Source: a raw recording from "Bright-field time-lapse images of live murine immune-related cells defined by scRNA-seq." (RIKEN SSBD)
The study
The depositors filmed single live mouse cells, isolated them with an automated cell picker and profiled each by single-cell RNA sequencing, which gave its type. One set covers three cell lines (T cell, leukemia, hematopoietic progenitor); the other covers primary blood CD4+ T, CD8+ T and B cells.

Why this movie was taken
It is one recording of many, made to pair label-free images of a living cell with its sequencing-defined type, and was not chosen for any event. The cell is from the leukemia line, imaged in a mixture of the three lines (inferred from the file name). Greyscale bright field, 20x objective, one focal plane; brightness is optical contrast and depends on focus, not a reporter. 30 frames, 1 min apart, 0 to 29 min. The field is 32 x 32 µm, enlarged 4x to 0.08 µm per pixel, with fixed contrast. The crop appears re-centred on the cell in each frame (inferred), so travel across the dish cannot be read. Any other cell in view is of unknown type. No treatment or control is recorded; medium, temperature and substrate are unknown.

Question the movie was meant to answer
No specific question is recorded; what do the cell's shape, outline and internal texture look like from minute to minute, and do they change?

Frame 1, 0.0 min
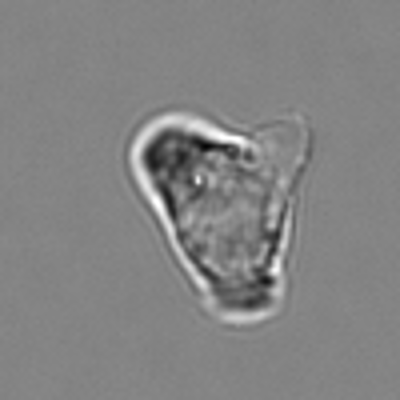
This is a single mouse leukemia-line cell, a blood-lineage cell whose shape is set by the cortex, a thin actin-myosin layer under the plasma membrane. In motile leukocytes generally, branched actin pushes out thin, organelle-free sheets at the front, while myosin II squeezes the cortex elsewhere and can drive blebs or pull in a rear. With no label, contrast comes from thickness, refractive index and focus, so the molecules themselves stay unseen. The recording asks how much the outline and internal texture change from minute to minute in a cell whose type is assigned by sequencing.

The cell is already polarized rather than round, about 17 µm long and 14 µm wide. At one corner it extends a faint, nearly textureless fan, probably a lamellipodium too thin to hold organelles, though a flattened bleb could look similar. The bright-edged lobe beside it and the narrow opposite end are thicker or sit higher above the focal plane. The broad mottled interior probably includes the nucleus, but no nuclear envelope can be traced with confidence. One small refractile granule, perhaps a lipid droplet or vesicle, lies near the thick lobe. The continuous outline and lack of fragmentation suggest an intact cell; one frame cannot show whether the fan is advancing or retracting.

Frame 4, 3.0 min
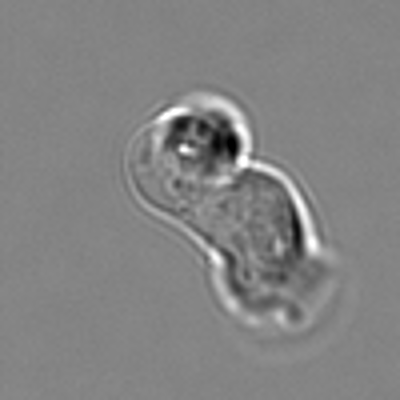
The cell is remodelling its cortex faster than once a minute, replacing one protrusion with another while keeping one thick, granule-bearing lobe. The first fan is gone by 1 min, so it was short-lived. A raised, pointed extension then appears at the end opposite the granules, and by 2 min that end carries a thin, nearly featureless sheet as the cell stretches to about 22 µm. By 3 min the sheet has given way to blurred, ruffle-like folds that probably lift off the substrate.

Actin assembly probably drives these sheets, while myosin contraction may round the granule lobe and sharpen the cleft beside it. Organelles gathered away from a thin sheet would fit a uropod-like rear, as in other leukocytes. However, a smooth, thin-edged bulge, either a bleb or a lamella, now swells beside that lobe, so polarity is not settled, and the re-centred crop hides any travel. The one-sided cleft is better explained by bending or contraction than by division.

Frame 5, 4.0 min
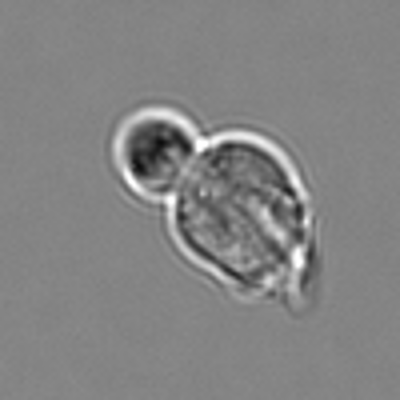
The cell has pinched its granule-bearing lobe into a nearly round knob about 6-7 µm across, joined to the body by a neck roughly 5 µm wide. The cleft now indents both sides, and the smooth bulge beside the lobe has been withdrawn, whether it was bleb or lamella. A contractile actin-myosin band at the neck, with cortical tension rounding the knob, would produce this and fits a uropod-like rear. The much smaller knob and lack of visible mitotic features make division unlikely, but a faint boundary crosses the neck, so a small attached cell or fragment remains possible.

At the opposite end, the cell has drawn in its broad sheet, leaving a narrow fin and ridges over the body, probably folded membrane. The body is now more compact and its edge thicker. The lobe's bright granule is no longer distinct; a smaller spot near the neck could be it, displaced, or another vesicle in focus.

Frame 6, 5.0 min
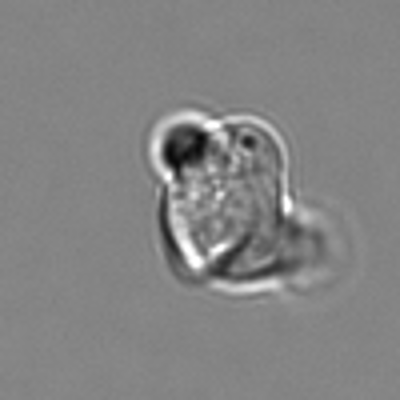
The cell is drawing its granule-bearing knob back into the body while pushing out a new protrusion near the opposite end. The knob now projects about 3 µm beyond the neck, roughly half as far as before. The neck is still about 5 µm wide, but the boundary across it is gone and the texture runs into the body. This favours a lobe of the same cell over an attached fragment and makes division less likely still, although a knob tilting over the body could look similar. Continued rear contraction, pressing cytoplasm forward, is one plausible cause.

At the other end, the narrow fin has been replaced by sharp, converging ridges, probably folded membrane, and a blurred extension roughly 5 µm long that probably rises out of focus. It could be an actin-driven ruffle or a pressure-driven bleb. Bright granules and a ringed dark spot, perhaps a vacuole, now show in the body; they may have moved or simply come into focus.

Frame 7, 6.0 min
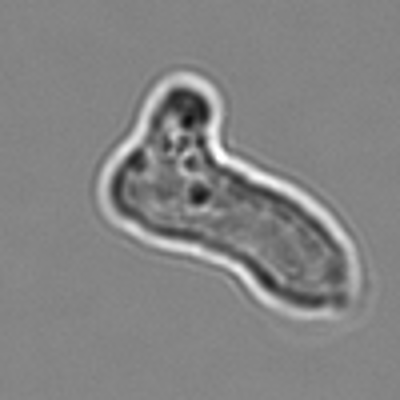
The cell has moved most of its body into a thick, curved extension, going from a folded, compact form to a bent shape about 22 µm long within one minute. The extension is roughly 7 µm wide and filled with mottled cytoplasm, so it is more than a thin lamellipodium. Actin-driven advance at the far end, with cortical contraction pushing cytoplasm forward, could produce it. The ridges have vanished, probably because folded membrane opened out to cover the longer shape. However, a cell tilted or folded over itself at 5 min could look similar after simply lying flat.

The granule-bearing knob now projects about 5 µm on a broad base, so its apparent withdrawal was reversed or was partly tilting. Vesicle-like dark spots, some bright-ringed, line up from the lobe into the body, further supporting one continuous cell with a uropod-like, organelle-rich end. They may be vacuoles, though focus affects their contrast. A rounded shoulder also bulges beside the lobe.

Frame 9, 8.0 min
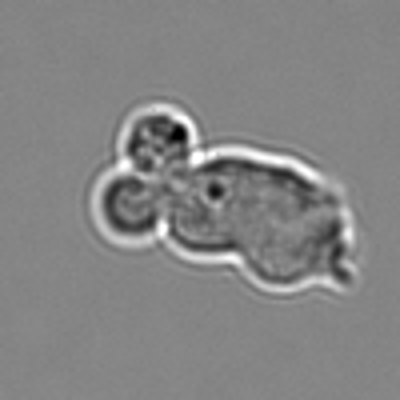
The cell is tightening its cortex around the rear, sorting it into two rounded lobes, after a brief overall contraction. It shortened by about 4-5 µm at 7 min, then regained about 3 µm by 8 min as the clefts formed, with a broader body than at 6 min. The shoulder first swelled smoothly at 7 min, then was cut off by a sharp cleft into a knob about 5 µm across. This knob looks nearly free of granules, whereas its neighbour still carries the clustered vesicles. Local actomyosin contraction probably made the clefts, and squeezing the rear may have helped to lengthen the cell again, although part of the regained length is the knob itself bulging out. The smooth knob could be a large bleb of squeezed cytoplasm, but its start as a broad shoulder suggests constriction contributed.

The granule lobe lost its thick edge at 7 min and regained it by 8 min, so it either flattened briefly or passed through focus; its granules persisted. The dark, bright-ringed spot, now on the body side of the clefts, also persists, which favours a real vacuole or granule.

At the front, the smooth end crumpled at 7 min into ruffle-like folds, leaving a short spike that is still there at 8 min, so the advance seen at 6 min was interrupted. Several unequal lobes argue against division; the still-active front gives no clear sign of apoptosis.

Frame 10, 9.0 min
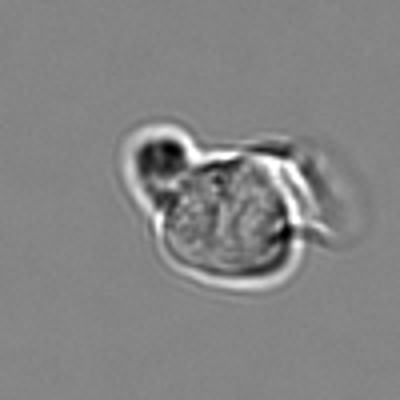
The cell has reabsorbed its smooth rear knob and rounded its body, while raising a new veil-like protrusion at the front. The knob is gone within a minute, leaving at most a small dark shoulder below the granule lobe. Such quick reversal fits a bleb pulled back as its cortex rebuilds, or a constriction that relaxed. A lobe tilted beneath the body could also disappear this way.

The body is now a compact mass about 11 µm across, probably drawn in by cortical tension and thicker than before. At the front, a faint sheet reaches about 5 µm beyond it, with sharp ridges at its base; this is probably an actin-driven ruffle rising out of focus, similar to those at 3 and 5 min.

The granule lobe persists, though smaller and darker; its granules are no longer resolved, probably because it lifted out of focus. A fainter dark spot in the body may be the earlier vacuole. The rear lobe's persistence while sheets turn over opposite it strengthens the case for a stable front–rear axis.

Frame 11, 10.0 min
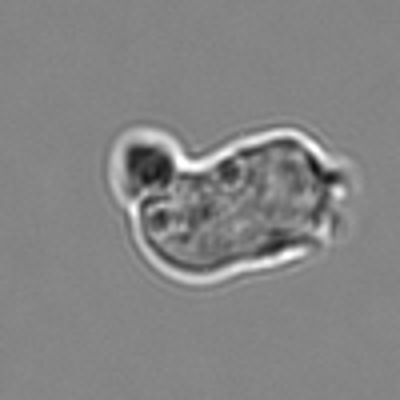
The cell is re-elongating: its granular cytoplasm now occupies much of the space the veil covered a minute ago. The main body has stretched from about 11 to 15 µm, yet the length from rear lobe to front tip stays near 19 µm. This suggests that cytoplasm flowed forward behind the veil, or the veil folded back as the body advanced; one minute is too coarse to tell. As at 5-6 min, a compact, ruffled cell has become longer and smoother, probably by opening out folded membrane. The front is now blunt, with only a ragged rim of about 2 µm, perhaps small ruffles.

The granule lobe persists as a dark knob, still contracted or raised out of focus. The body bulges beside it with its edge curving under the lobe's base, so the lobe may partly overlie the body. Ringed spots reappear, one near the cleft and one in this bulge, consistent with vacuoles, though refocusing alone could reveal them.

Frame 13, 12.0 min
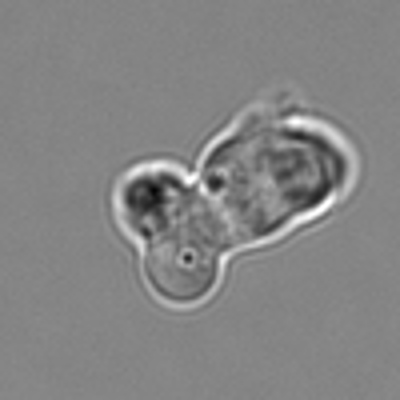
The cell first stretched its front into a taper, then shifted cytoplasm into a broad, rounded front while constricting its middle and swelling a smooth-edged bulge at the rear. At 11 min it was about 22 µm long; by 12 min it had shortened to about 19 µm. A sharp cleft beside the granule lobe has narrowed the waist from about 10 to 6-7 µm, probably through actomyosin contraction.

The new bulge, about 6 µm wide and 4-5 µm deep, has a round, even outline and few granules, unlike the dark, granular lobe beside it, although its faint texture is not clearly weaker than the body's. The outline and speed favour a bleb, with pressure pushing cytosol against a weakened cortex, and resemble the smooth knob at 7-8 min. A local constriction could contribute. It holds one ringed spot, perhaps a vesicle, so it is not organelle-free.

The granule lobe persists on a broader base, and a thin ruffle-like veil now rises from the side of the front, so the protrusive site has shifted.

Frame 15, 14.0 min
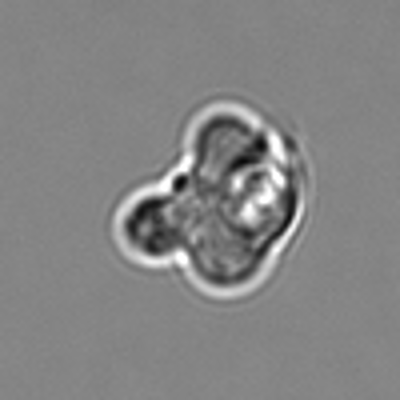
The cell has run another extend-and-collapse cycle. By 13 min it stretched to about 23 µm and pushed out a ragged, crumpled sheet at the front, probably actin-driven ruffling. By 14 min it had pulled that front in, shortening to about 15-16 µm while two rounded lobes bulged sideways to a similar width. Cortical contraction along the long axis, displacing cytoplasm sideways, could explain this, although the front may instead have folded up over the body. The bright, curved structures there are probably stacked membrane folds; a closing macropinocytic cup is possible but unproven.

The smooth rear bulge was almost gone within a minute, leaving a thin dark-edged remnant at 13 min. Such rapid reversal strengthens the bleb reading.

The granule lobe persists through both changes, pinched to about 5-6 µm across, and a dark granule or vacuole stays beside its cleft. The rear thus remains the stable pole while the front is rebuilt.

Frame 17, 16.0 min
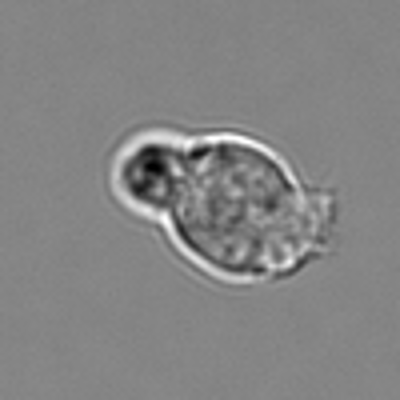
The cell has unfolded its collapsed front and then rebuilt it as a small sheet in a new direction. By 15 min the body is an oblique, tapered mass about 17 µm long. The stacked folds are replaced by even, mottled cytoplasm, and one side lobe has merged into a thin-edged margin. This strengthens the idea that the folds store membrane for the next extension, though a front folded over the body could simply have dropped flat.

By 16 min the cell has lost the other side lobe too and drawn its body into a smooth oval about 10 µm wide, probably under cortical tension. A ragged, nearly featureless sheet now reaches 2-3 µm beyond the front, probably an actin-driven lamellipodium or ruffle, with small folds at its base. The front has swung away from its earlier corner, although whole-cell rotation could contribute.

The granule lobe remains pinched at the rear. The dark feature beside its cleft is now wedge-shaped, so it may be a membrane fold rather than the granule or vacuole suggested earlier.

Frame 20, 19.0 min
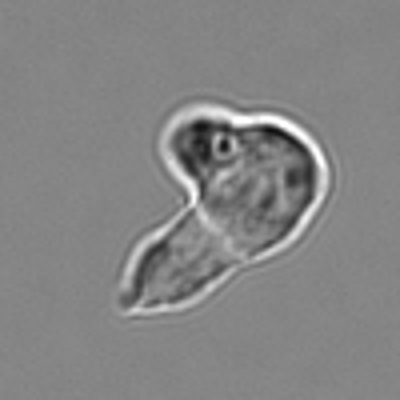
The cell has rounded up, widened its ruffling to a new side, then thrown out a large new extension from its flank. At 17 min it drew into a body about 11 µm across and nearly absorbed the granule lobe; bright internal bands may be folded membrane. Protrusion did not stop while it rounded: a faint veil still reached 3-4 µm beyond the old front, probably the sheet of 16 min lifted partly out of focus. By 18 min the lobe was distinct again, the old front was a smooth margin about 2 µm wide, and a crumpled, probably actin-driven ruffle had formed on the neighbouring side. By 19 min a thick, tapered extension about 9-10 µm long and 5-6 µm wide projects from the flank, bending the cell's axis.

The extension's smooth outline and finely textured, granule-poor cytoplasm would fit pressure-driven outflow, perhaps helped by actin at its pointed tip. A thin line crosses its base, possibly remnant cortex left behind a bleb, a membrane fold, or the thick body's edge overlying it. An overlapping neighbour is less likely, and the unequal shape argues against division.

The dark spot beside the cleft is round from 17 min and ringed by 19 min, so the granule or vacuole reading now seems better than the fold suggested at 16 min.

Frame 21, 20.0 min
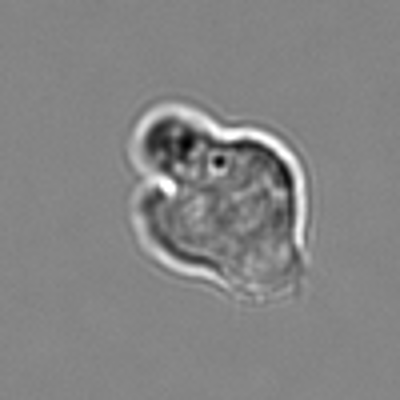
The cell has absorbed its flank extension into the body and opened a new thin front roughly opposite the granule lobe, restoring a straighter front-rear axis. In one minute the 9-10 µm taper became a broad, rounded shoulder with granular cytoplasm continuous with the body, and the line across its base vanished. This makes an overlapping neighbour less likely still and suggests remnant cortex that disassembled or a fold that flattened. Cortical contraction may have pulled the extension in, or the body may have flowed into it.

At the new front, the cell edge thins into a faint, scalloped margin about 4-5 µm wide, probably an early actin-driven ruffle or lamellipodium.

The granule lobe is again a distinct knob, about 5-6 µm across, with a deep cleft on the shoulder side. The intense bright spot there is probably light focused by tightly folded membrane, though a refractile granule is possible. The ringed dark spot now lies farther into the body relative to the lobe, probably a vacuole or granule carried by flow, or left behind as the lobe was squeezed out.

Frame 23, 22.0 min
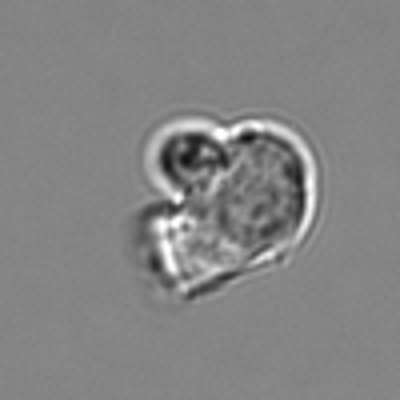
The cell relaxed its rear constriction while extending a thin front, then re-pinched the rear and folded the front up. By 21 min the deep cleft had opened, the granule lobe merged broadly into a tapering body, and a faint sheet, probably an actin-driven lamellipodium, reached 4-5 µm forward beside a short side spike. By 22 min the sheet was gone and the lobe was a knob about 6 µm across, with clefts on both sides, probably tightened by actomyosin. The cell shortened from about 20 to 15 µm.

Straight, sharp edges and a blurred flap now border the front and the flank below the lobe, probably membrane folded up as the body shortened. The bright spot at 20 min vanished with its cleft, and similar spots mark both new clefts, which favours folded membrane over a granule.

The body now shows a rounded, finely mottled region about 7-9 µm across, possibly the nucleus or simply its thickest part. The ringed vacuole-like spot cannot be followed to 22 min; it may have moved or left focus.

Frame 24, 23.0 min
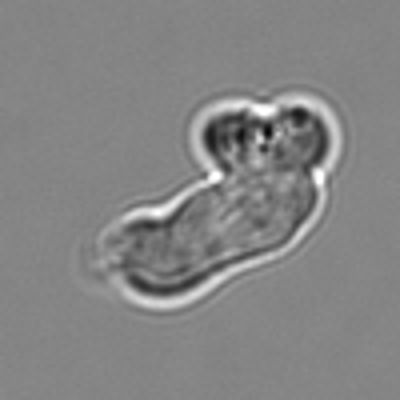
The cell has pushed its body into a thick new extension while tightening a wider constriction around its rear, stretching from about 15 to 22 µm in one minute. The extension lies on the side that carried the sharp folds and blurred flap at 22 min, roughly 80° from the direction of the thin sheet at 21 min, so the front has been re-sited or the whole cell has turned. Paired clefts now set off a two-lobed cap about 10 µm wide, behind a neck of about 8 µm. One lobe is probably the earlier knob; the other probably came from the adjoining body shoulder, so the constriction now encloses more of the cell. A contractile actomyosin band with the body advancing through it would fit, as described in other amoeboid leukocytes, but no band is visible.

The sharp folds at the front and flank have disappeared as the outline lengthened, again consistent with folded membrane being opened out. Mottled cytoplasm fills the extension, and only its tip bears a small, faint ruffle, so bulk flow probably dominates over thin-sheet growth.

Dark and bright granules cluster between the rear lobes, keeping the rear organelle-rich. The rounded mottled region is no longer distinct, which weakens the nuclear reading, although a nucleus could have deformed.

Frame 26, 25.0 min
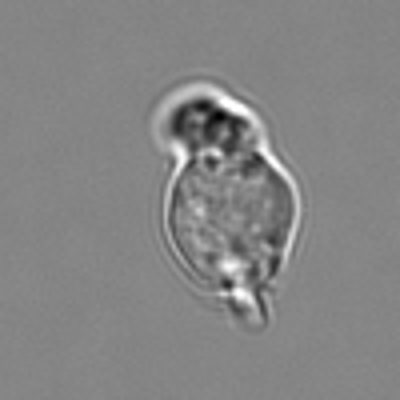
The cell has ended its long extension, drawing the front back into an oval body about 10 µm wide by 25 min and restarting protrusion in a new direction. At 24 min the body was broad and its front folded, with straight ridges and a thin flap 2-3 µm wide, probably membrane gathered as the cortex shortened. By 25 min most of those folds are gone, and a small finger-like flap, about 3-4 µm long, projects from the front. It is probably an actin-driven ruffle; whole-cell rotation could explain part of its new direction.

The two-lobed rear cap shrank from about 10 to 6-7 µm within the first minute, so the wider constriction was transient. One lobe probably flowed back into the body, though tilting could hide some of it. The sharp line crossing the neck at 24 min was probably the body's edge overlying the knob, because texture runs through by 25 min. A ringed dark spot reappears at the neck, consistent with the earlier vacuole, while dark, granular material still fills the rear.

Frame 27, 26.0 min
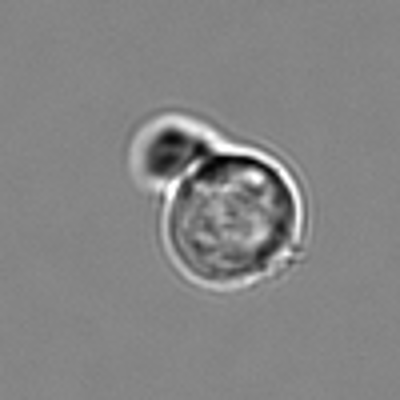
The cell has rounded up between extensions, pulling in its front and drawing the body into an almost perfect circle about 10-11 µm across, while overall length falls from about 20 to 16 µm. Raised cortical tension over most of the body would produce this, as proposed for the rounding at 9 and 17 min. The even, thick edge suggests the body is now taller. The finger-like flap is gone, leaving a ragged tuft of about 1-2 µm on the flank, probably a collapsed or newly forming ruffle. Curved bands inside may be folded membrane stored as the outline shortened.

The rear knob has narrowed and tilted to one side. It is dark and blurred, so it probably rises out of focus, and its granules and the ringed spot are no longer resolved. A bright line crosses part of the neck, but dark material bridges the rest; the body's edge overlying the knob explains this better than separation. Earlier rounding reversed within minutes, so mitotic rounding is unlikely.

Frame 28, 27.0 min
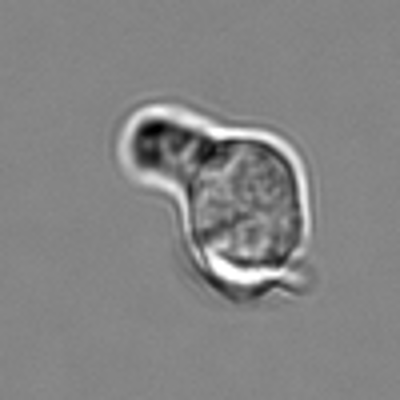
The cell is leaving its rounded state by relaxing the rear constriction and starting a new front roughly opposite the knob. The body has lost its circular outline and narrowed from about 11 to 9-10 µm, while the cell lengthens from about 16 to 18 µm. The bright line across the neck is gone and granular texture now runs from knob to body through an opening about 5 µm wide. This supports the overlying-edge explanation at 26 min, and the quick reversal weakens mitotic rounding further. The knob projects farther, about 6 µm, either because it dropped back toward the focal plane or because cytoplasm flowed into it; its dark granules are resolved again.

At the front, the cell raises a curved ridge about 7-8 µm across, spanning most of the body's width, with a thin, pointed margin beyond it, probably an actin-driven ruffle or upturned lamellipodium. A shallow bleb out of focus is possible. The ragged flank tuft is now a blurred flap about 2 µm long, so it was probably an early ruffle. The curved internal bands have faded, consistent with stored folds opening out.

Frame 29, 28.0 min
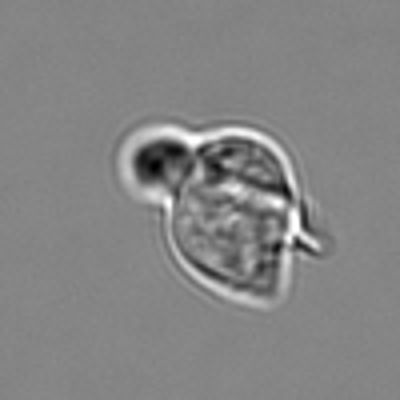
The cell is filling its new front with cytoplasm while tightening its rear again. The curved ridge seen at 27 min is gone, and mottled cytoplasm now extends into a blunt, tapered corner, widening the body to about 14 by 10 µm. As at 10 min, the body probably flowed into the space the ruffle had marked out, or the ruffle fell back and merged with it.

Clefts now indent both sides of the neck, rounding the knob to about 5-6 µm, probably through renewed cortical contraction. Its dark granules blur together, so it has probably lifted out of focus again, although dark, granular material remains just inside the neck.

A sharp paired bright and dark band crosses the body from near the neck to the opposite flank, setting off a cap. This is probably a membrane fold or shallow furrow, perhaps a wider constriction beginning as at 23 min; the outline shows no matching two-sided cleft, which argues against division. Near the band's flank end, the blurred flap has become a sharp spike about 2-3 µm long, either a narrowed ruffle or one seen edge-on.

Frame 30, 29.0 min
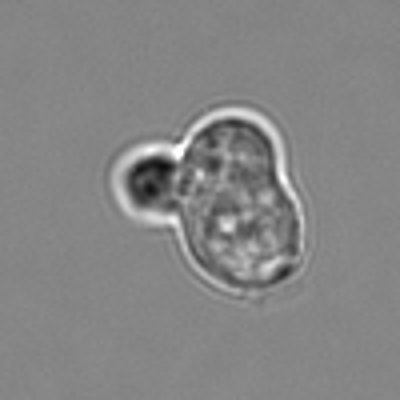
The cell has drawn in its pointed front and flank spike while swelling the cap beside its rear knob into a rounded lobe about 7-8 µm wide. The band that set off this cap is gone, and granular texture runs from lobe to body, so it was probably a membrane fold that opened as cytoplasm pushed in. A shallow dent remains where it met the flank, so a weak constriction could have contributed. The lobe's granules make it less like a simple cytosol-filled bleb, and three unequal lobes argue against division.

The knob stays pinched at about 5-6 µm, with dark granules at its neck. At the blunted front, a short fold and a faint margin about 1 µm wide may be a collapsed ruffle or the start of another.

Over 29 minutes, the cell has repeatedly rebuilt its front and flanks while usually keeping one granule-rich knob. This supports a persistent uropod-like pole, although net migration remains untested.

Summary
This leukemia-line cell is polarized and amoeboid. It rebuilds its front within a minute or two while usually keeping one granule-bearing rear lobe. Known leukocyte mechanics offer a likely explanation: actin assembly pushes out thin sheets and ruffles, while actomyosin contraction pinches the rear and presses cytoplasm forward. Neither molecule was visible.

The cell began wedge-shaped with a thin fan, gone by 1 min, and pinched its rear lobe into a knob by 4 min. It then alternated between long forms of about 22-24 µm (6, 8, 11, 13, 23 min) and compact, often folded or rounded forms of about 15-19 µm (5, 9, 14, 17, 22, 26 min). The long forms covered up to about 210 µm² and the most compact about 135 µm², so the compact cell was probably taller. Smooth-edged, bleb-like rear lobes came and went at 7-9 and 12-13 min, and a thick flank extension at 19 min was absorbed by 20 min. The knob nearly merged with the body at 17 and 21 min, then re-formed. Its direction from the body was not fixed: the axis swung by about 80° between 8 and 13 min and by about 100° between 24 and 29 min. At 29 min the cell had a pinched knob, a broad granular lobe and a blunted front.

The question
The movie answers clearly for outline: shape changes every minute, from a wedge (0 min) to multiple lobes (8 min), an oval with a ragged sheet (16 min), a long bent form (23 min) and three unequal lobes (29 min). These changes are mostly reversible, and the cell neither divides nor fragments.

For internal texture the answer is partial. The body stays mottled and the rear often shows discrete granules, but the knob's overall darkness largely reflects thickness and focus: it faded at 7 min, when the lobe flattened or came through focus and only separate dark spots remained. Single spots cannot be followed reliably, and the nucleus was never identified with confidence. A re-centred crop cannot reveal net migration, and no forces were measured. Three other recorded cells of this line also show a rounded rear knob or tail with ruffles or spikes on the far side, whereas one recorded T-cell-line cell stayed round and almost unchanged for 29 minutes. The behaviour therefore recurs in the line, although these few cells cannot show how common it is.

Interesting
1. The knob re-formed after near-absorption at 17 and 21 min. The rear may keep a molecular memory, as a uropod might: in T cells with disrupted microtubules, CD44 and ERM proteins stay clustered even though no stable uropod forms (PMC2808253). Granules there would fit the lysosomes that collect in the uropod of migrating dendritic cells (PMC8184920). I am fairly confident that the knob recurs, less so that it is a uropod. Test: image labelled myosin II, phosphorylated ERM proteins, CD44 and lysosomes in an uncropped field, with and without ROCK inhibition.

2. Folds often appeared when the cell shortened and faded when it lengthened (5-6, 14-15, 22-23 min), and across the movie internal contrast was lower in longer forms (rank correlation about -0.65). Folds may store membrane for the next extension, much as finer surface wrinkles are thought to do in neutrophils (PMC5575107). Confidence is moderate, because tilting and greater height could mimic this, and the relation with length was weak in a second cell of the line. Test: three-dimensional imaging with a membrane dye, measuring surface area and volume.

3. Constrictions repeatedly set off rear lobes, some smooth-edged with few granules (8, 12 min) and some granular (23, 29 min). Pressure-driven blebs and contractile rings may both act here. Confidence in the mechanism is low. Test: faster imaging of labelled cortical actin and membrane, with blebbistatin; membrane advancing ahead of actin would indicate a bleb, whereas a myosin band would indicate constriction.

